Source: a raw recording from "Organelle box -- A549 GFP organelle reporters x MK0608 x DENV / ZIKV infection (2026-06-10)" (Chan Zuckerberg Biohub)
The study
Live A549 human lung adenocarcinoma cells carry one GFP organelle marker and one mCherry virus reporter, with or without dengue or Zika virus, and with MK-0608 (an inhibitor of viral genome replication) or its solvent DMSO.

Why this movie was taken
It is one of 9 fields of an uninfected well given 30 µM MK-0608, a drug-without-virus control for the Zika-infected and DMSO wells. Top left: GFP-G3BP1, a stress-granule marker, maximum projection that may not span the whole cell depth. Top right: label-free phase, one plane. Bottom left: mCherry pAL17, a Zika translocation sensor; from general knowledge, such sensors sit in the endoplasmic reticulum and move into the nucleus when cut by the viral protease. Bottom right: merge, GFP green, mCherry magenta. Only 4 frames, at 0, 6, 12 and 18 h after the first; cells can move, divide or detach unseen between them. Spinning-disk confocal, 0.352 µm per pixel, gamma 0.7, fixed contrast; bright parts can saturate. Bleaching, drift and focus are uncorrected. Fields of one well may overlap and are not independent replicates.

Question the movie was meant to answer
Without virus but with the drug, how do G3BP1, the sensor and the cells look over 18 h, and does anything change?

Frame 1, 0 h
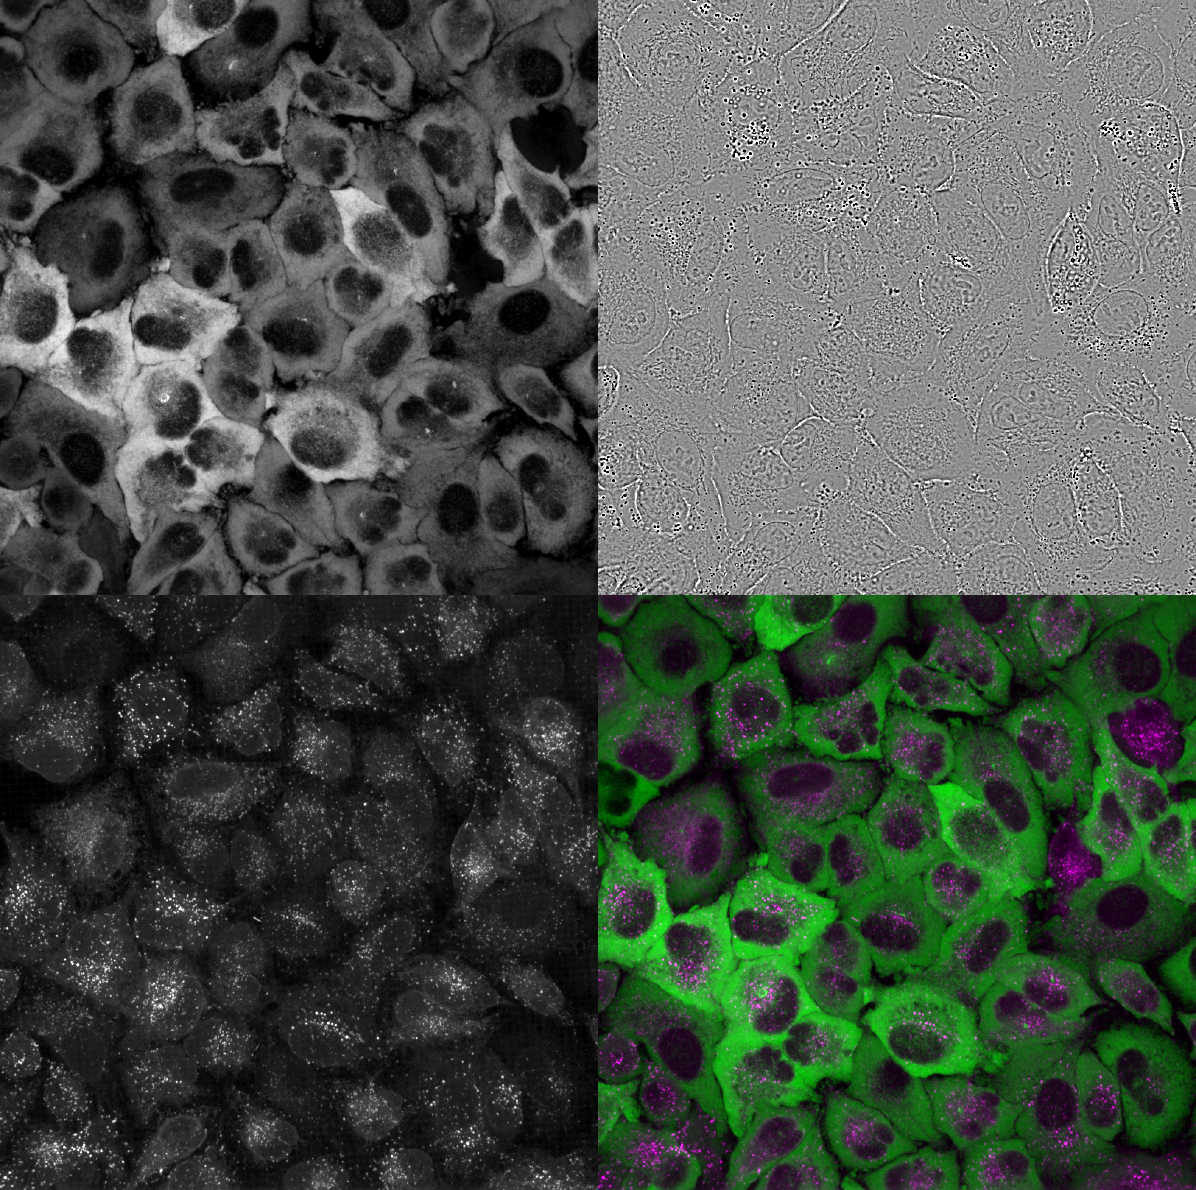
These A549 lung epithelial cells form a nearly confluent sheet of about 70 nuclei, with G3BP1 in the soluble state expected of unstressed cells. G3BP1 is an RNA-binding protein. When translation stalls and ribosome-free mRNA accumulates, it condenses with that RNA into stress granules (PMC10830107). Here GFP-G3BP1 fills the cytoplasm smoothly and is largely excluded from the nuclei, many of them lobed. Roughly a dozen cells hold one or a few small bright specks, or a ring, near the nucleus, too isolated to suggest a stress-granule response. Brightness differs several-fold between neighbours, and two cells toward one side of the field almost lack GFP but carry the sensor, so expression varies independently of stress.

The sensor should remain in the cytoplasm at ER membranes until the Zika protease, NS2B-NS3, releases its mCherry to the nucleus. It appears as a faint haze, in some cells with a thin rim around the nucleus as expected for ER and nuclear envelope, plus many puncta that are often beside the nucleus. The puncta are probably lysosomes, where mCherry resists degradation. Nuclear haze is generally no stronger than that of the surrounding cytoplasm, giving a virus-free baseline.

Phase shows intact cells, some packed with refractile granules, perhaps lipid droplets or vesicles. MK-0608, a nucleoside analogue, targets viral RNA synthesis; without virus, the coming hours test whether the drug itself triggers stress, a false sensor signal or cell loss.

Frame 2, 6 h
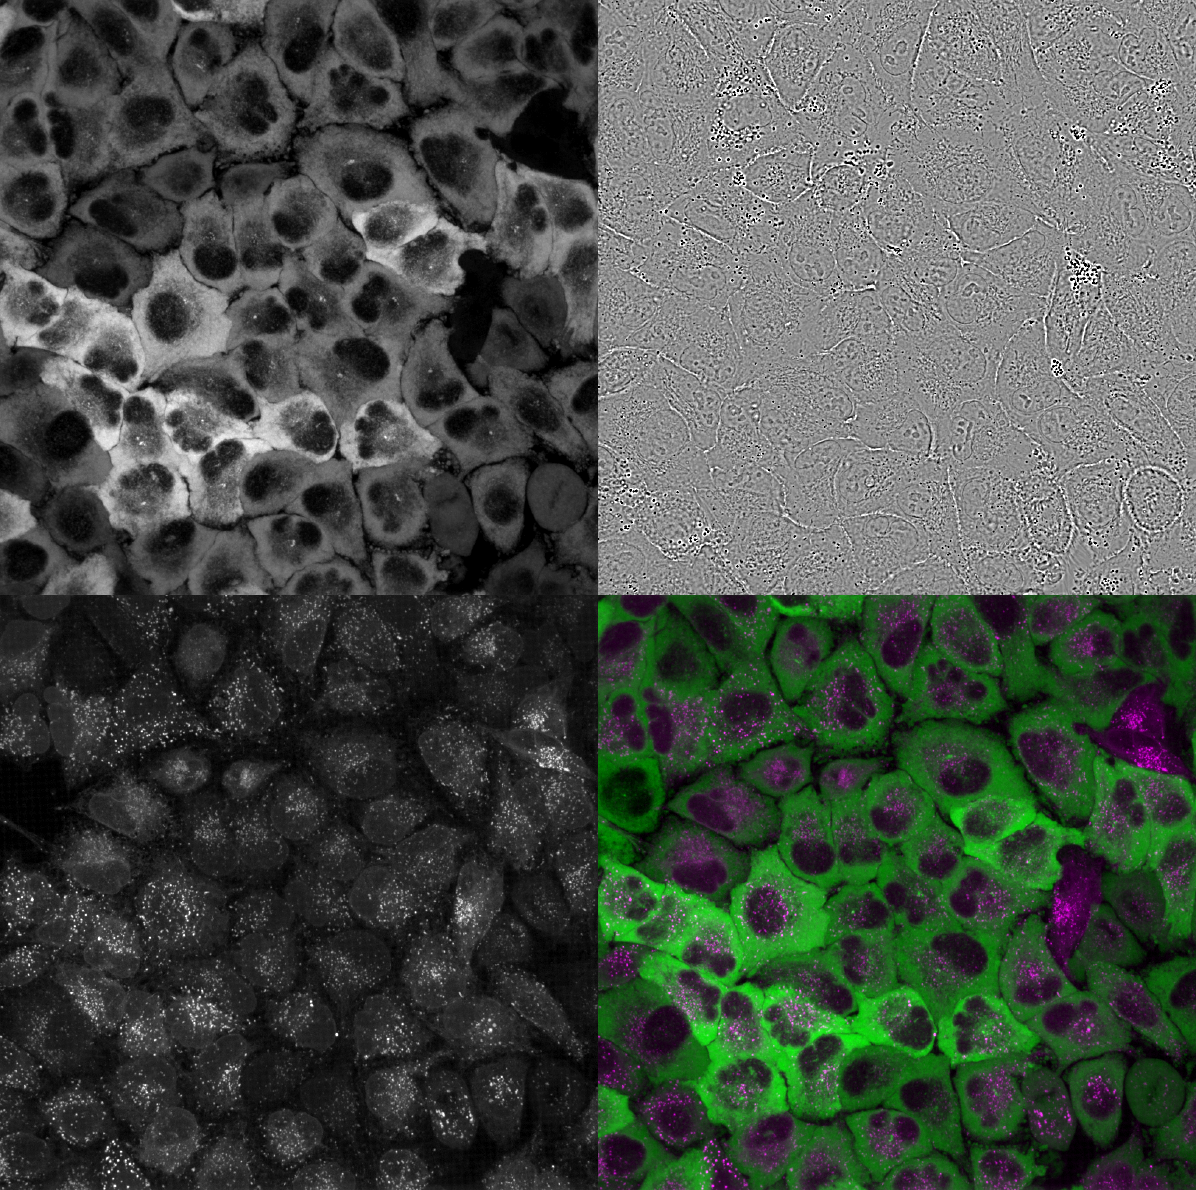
The sheet is alive, motile and dividing, without mounting a stress-granule response. Near the edge of the field two rounded cells, one about 20 µm across and sharply outlined in phase, are caught in mitosis. Their nuclear envelopes have broken down, so G3BP1 fills them evenly except for a narrow dark bar about 11 µm long and 2–3 µm wide, the shape expected of a metaphase plate of chromosomes that exclude the protein.

Other cells have probably divided since 0 h. Two dim neighbours have become four, including a small pair. One very bright cell is now two, and a large dim cell has given way to two small ones beside the lower GFP-poor cell. The upper GFP-poor cell is replaced by two adjacent cells, each with its own nucleus and cluster of sensor puncta. Nuclei number roughly 80, though migration across the field border also contributes.

G3BP1 specks lie singly or in small numbers beside the nucleus, often in the notch of a lobed one, in slightly more cells than at 0 h. Stress granules would typically be numerous and scattered, so these are more likely aggregates or centrosome-region deposits.

The sensor stays mostly punctate. The small pair has central haze, but its nuclear boundaries are too unclear to call translocation.

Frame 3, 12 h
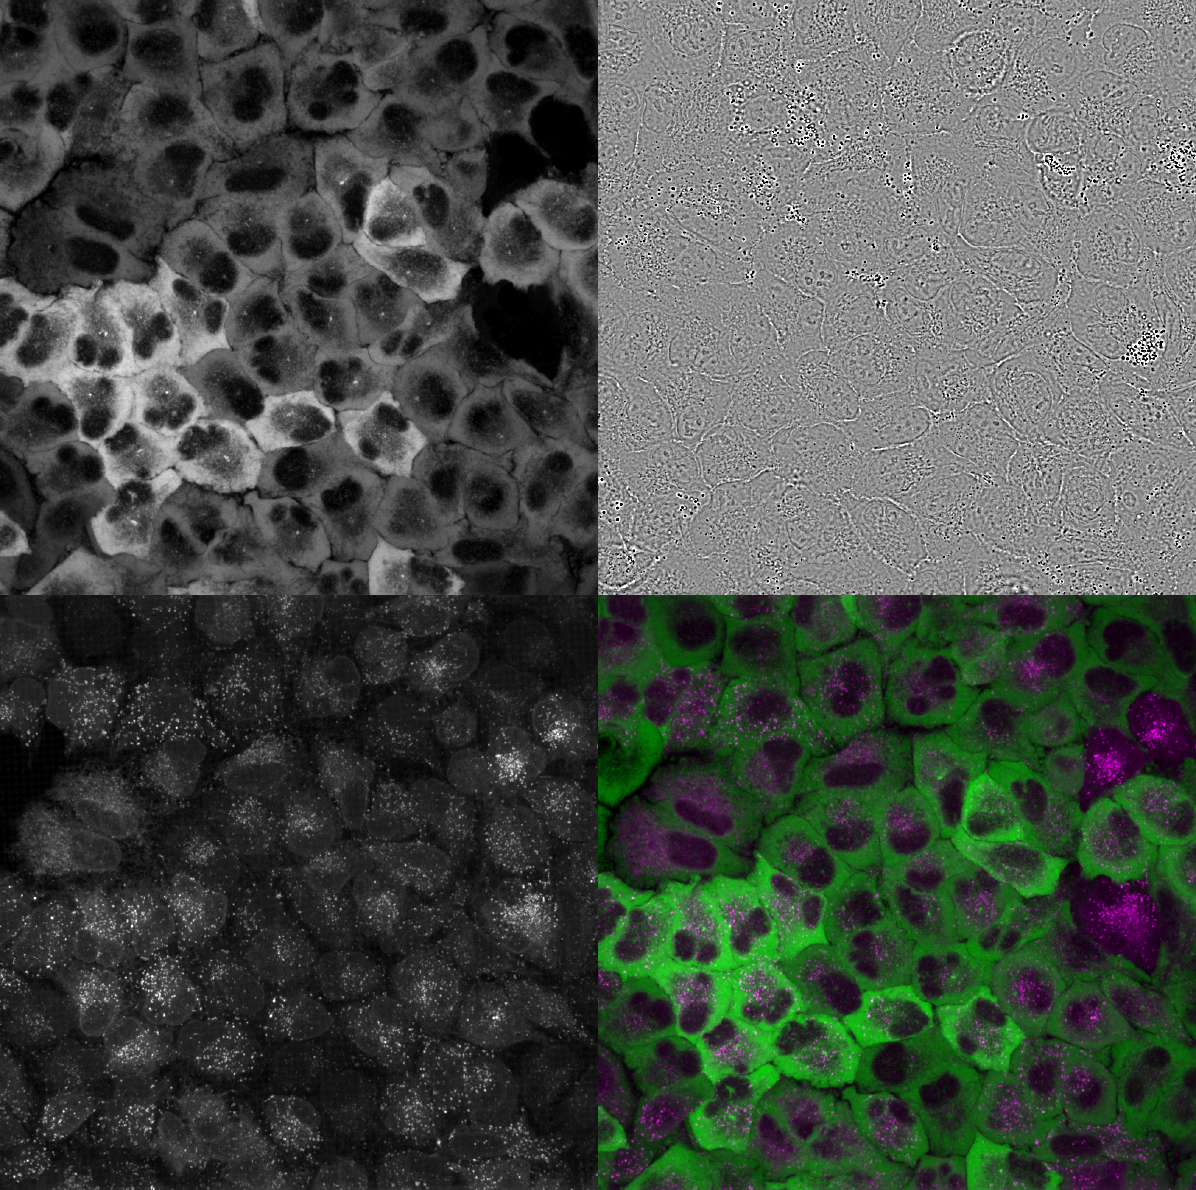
The sheet goes on packing more cells into the same area, with roughly 90 nuclei now, and G3BP1 stays soluble, so 12 h of MK-0608 without virus has not produced visible stress granules. The two metaphase cells are gone, and nucleated, spread cells occupy that area, as expected if mitosis finished, though the gap hides the divisions themselves. Near the upper edge, one cell has a rounded phase outline and little nuclear exclusion of G3BP1, but a cell border crosses it and no chromosome bar shows. Overlap with a neighbour or a recent division therefore fits as well as mitosis.

The small, dim pair has flattened and its nuclei are distinct. Sensor haze lies mainly around them, which weakens any reading of translocation at 6 h. Two other dim neighbours have spread into a broad area with hazy, perinuclear sensor, perhaps ER, and darker nuclei. The upper two GFP-poor cells have rounded out side by side, and the lower one has broadened from a spindle, so these cells too stay attached and motile.

G3BP1 specks remain one or a few per cell beside the nucleus and, allowing for the added cells, are about as frequent as at 6 h. That favours a stable juxtanuclear deposit over a progressive stress response.

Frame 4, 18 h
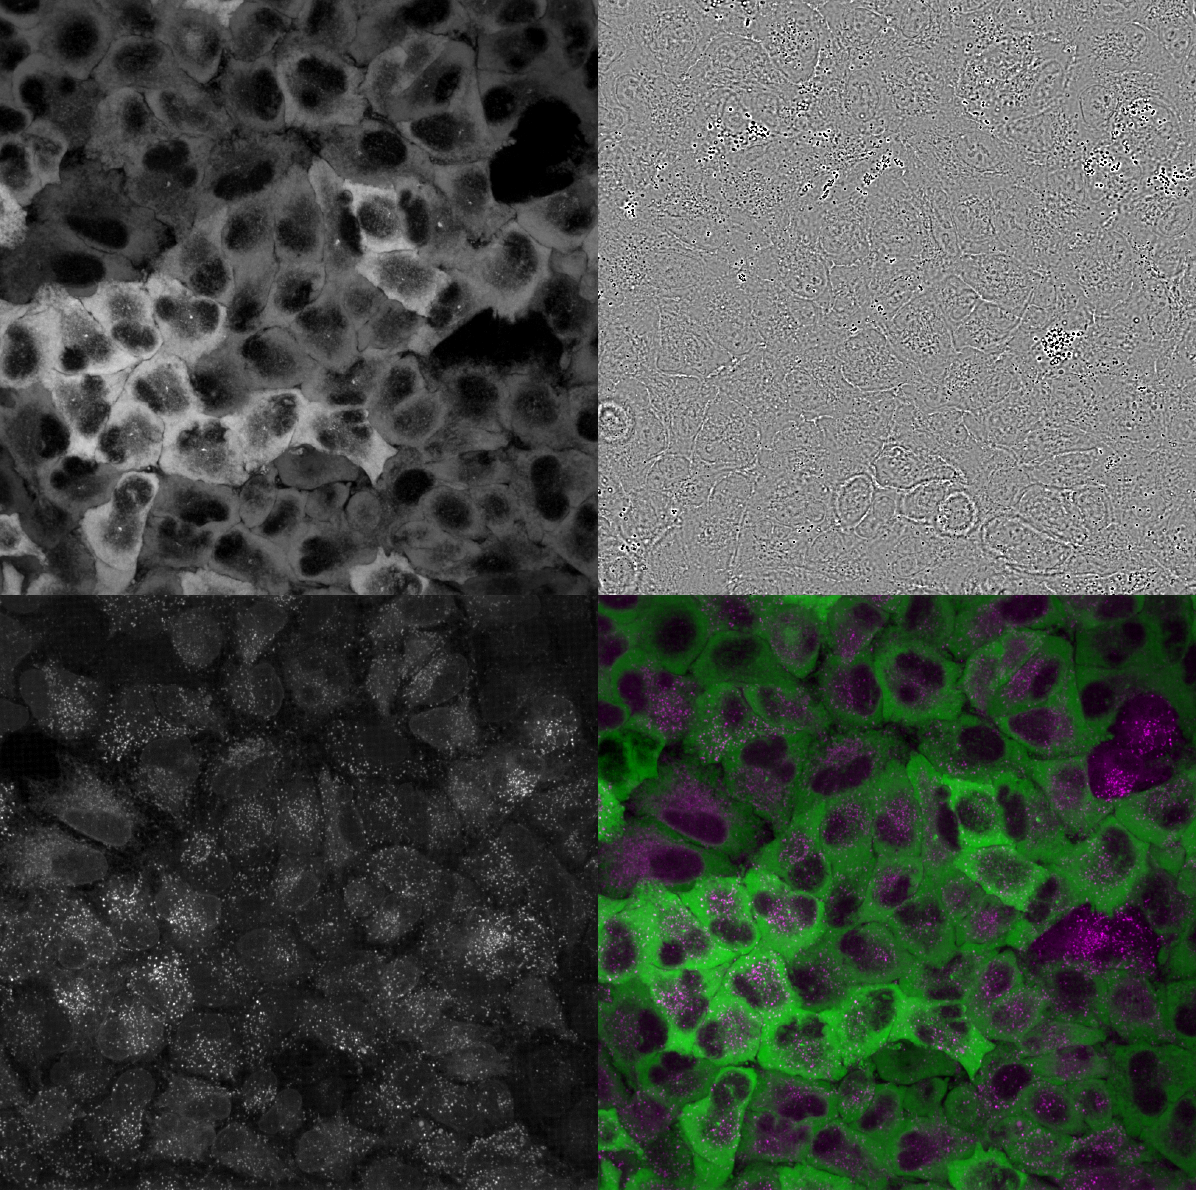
At 18 h the sheet is still nearly confluent and more crowded, with roughly 100 nuclei against about 70 at the start, so cells have kept accumulating in the presence of the drug. G3BP1 remains soluble. Its specks are fewer than at 12 h and still lie singly or in small numbers near nuclei, which argues against a building stress response.

Toward the lower edge, several small cells now have sharp, rounded phase outlines, and one about 12 µm across shows little nuclear exclusion of G3BP1. It is far smaller than the 20 µm metaphase cell seen at 6 h and shows no chromosome bar, so a new daughter, crowding, lifting off or early death fits better than metaphase. At one edge an out-of-focus rounded body has no matching G3BP1 in the sheet beneath and may be a detached cell. The rounded outline near the upper edge is gone. Small bright cells with faint nuclei lie there beside a spread neighbour, compatible with a completed division.

The upper two GFP-poor cells have spread and pressed together, while the third has stretched sideways, showing continued motility. The sensor stays punctate, with perinuclear haze in the dim cells and no clear nuclear shift. Thus this field shows no obvious drug toxicity or false sensor signal, although brief responses, limited cell loss or slowed proliferation could escape detection.

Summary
These A549 cells would report two kinds of trouble. Stalled translation would condense G3BP1 with mRNA into stress granules, and Zika protease would release the sensor's mCherry into nuclei. Neither response is visible in any of the four frames.

At 0 h the cells form a nearly confluent sheet, with smooth cytoplasmic G3BP1 and a punctate sensor. By 6 h cells have moved and reshaped; two rounded cells are in mitosis, with G3BP1 throughout except for a dark bar the size of a metaphase plate, and several new pairs suggest recent divisions. By 12 h spread, nucleated cells occupy the area of the mitoses. At 18 h the sheet is intact and more crowded, with several small, sharply outlined cells toward the lower edge that may be newly divided, crowded or detaching. Counted by eye, nuclei rise from about 70 to about 100. Isolated G3BP1 specks, present from the start, persist beside nuclei without spreading through the cytoplasm. Sensor haze around the nuclei of the dim cells at 12 and 18 h is probably ER.

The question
The movie answers partly. In this field, cells given MK-0608 without virus keep soluble G3BP1, a punctate sensor without clear nuclear translocation, and a nearly confluent sheet. What changes is cell position, shape and number. Specks rise slightly to 6 and 12 h and fall by 18 h. Two vehicle-treated, uninfected fields look alike, with similar numbers of specks, so the specks are not evidence of a drug effect. In two Zika-infected fields without drug, by contrast, many cells gain scattered bright granules by 12 to 18 h, and responding nuclei in the one measured hold several times more sensor than their surroundings. Both reporters can therefore reveal a response when one occurs.

It cannot show that the drug is inert. There is no pre-drug frame, six-hour gaps could hide brief stress or cell loss, and the rise in nuclei mixes division with migration and was not compared with vehicle. Mean G3BP1 brightness falls about 15% here and 18% in another field of this well, against 3% and 9% in the two vehicle fields; bleaching, focus, crowding and well differences could explain this.

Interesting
1. G3BP1 specks often sit in the notch of lobed nuclei, most clearly at 6 and 12 h, and similar specks occur in vehicle-treated cells. They could be aggregates, or deposits near the centrosome, which may indent the nucleus. The position is fairly clear; the identity is a guess. Staining for pericentrin, poly(A) RNA and p62, with arsenite-treated controls, would separate these from stress granules.

2. The GFP-poor cells carry the sensor and repeatedly coincide with clusters of refractile granules, though some GFP-positive cells have them too. The upper one is replaced by two by 6 h, probably by division, and both remain GFP-poor, as a heritably silenced subclone would. They may be in a different metabolic or secretory state. With so few cells, confidence is low. Lipid-droplet, lysosome and lamellar-body dyes, plus sorting by GFP, would test it.

3. Bright G3BP1 cells remain grouped in a patch from 0 to 18 h, suggesting that expression level is inherited within clones. Confidence is moderate, because lineages were not followed. Imaging every 10 minutes with lineage tracking would test this, and an arsenite challenge could ask whether bright cells form granules more readily.

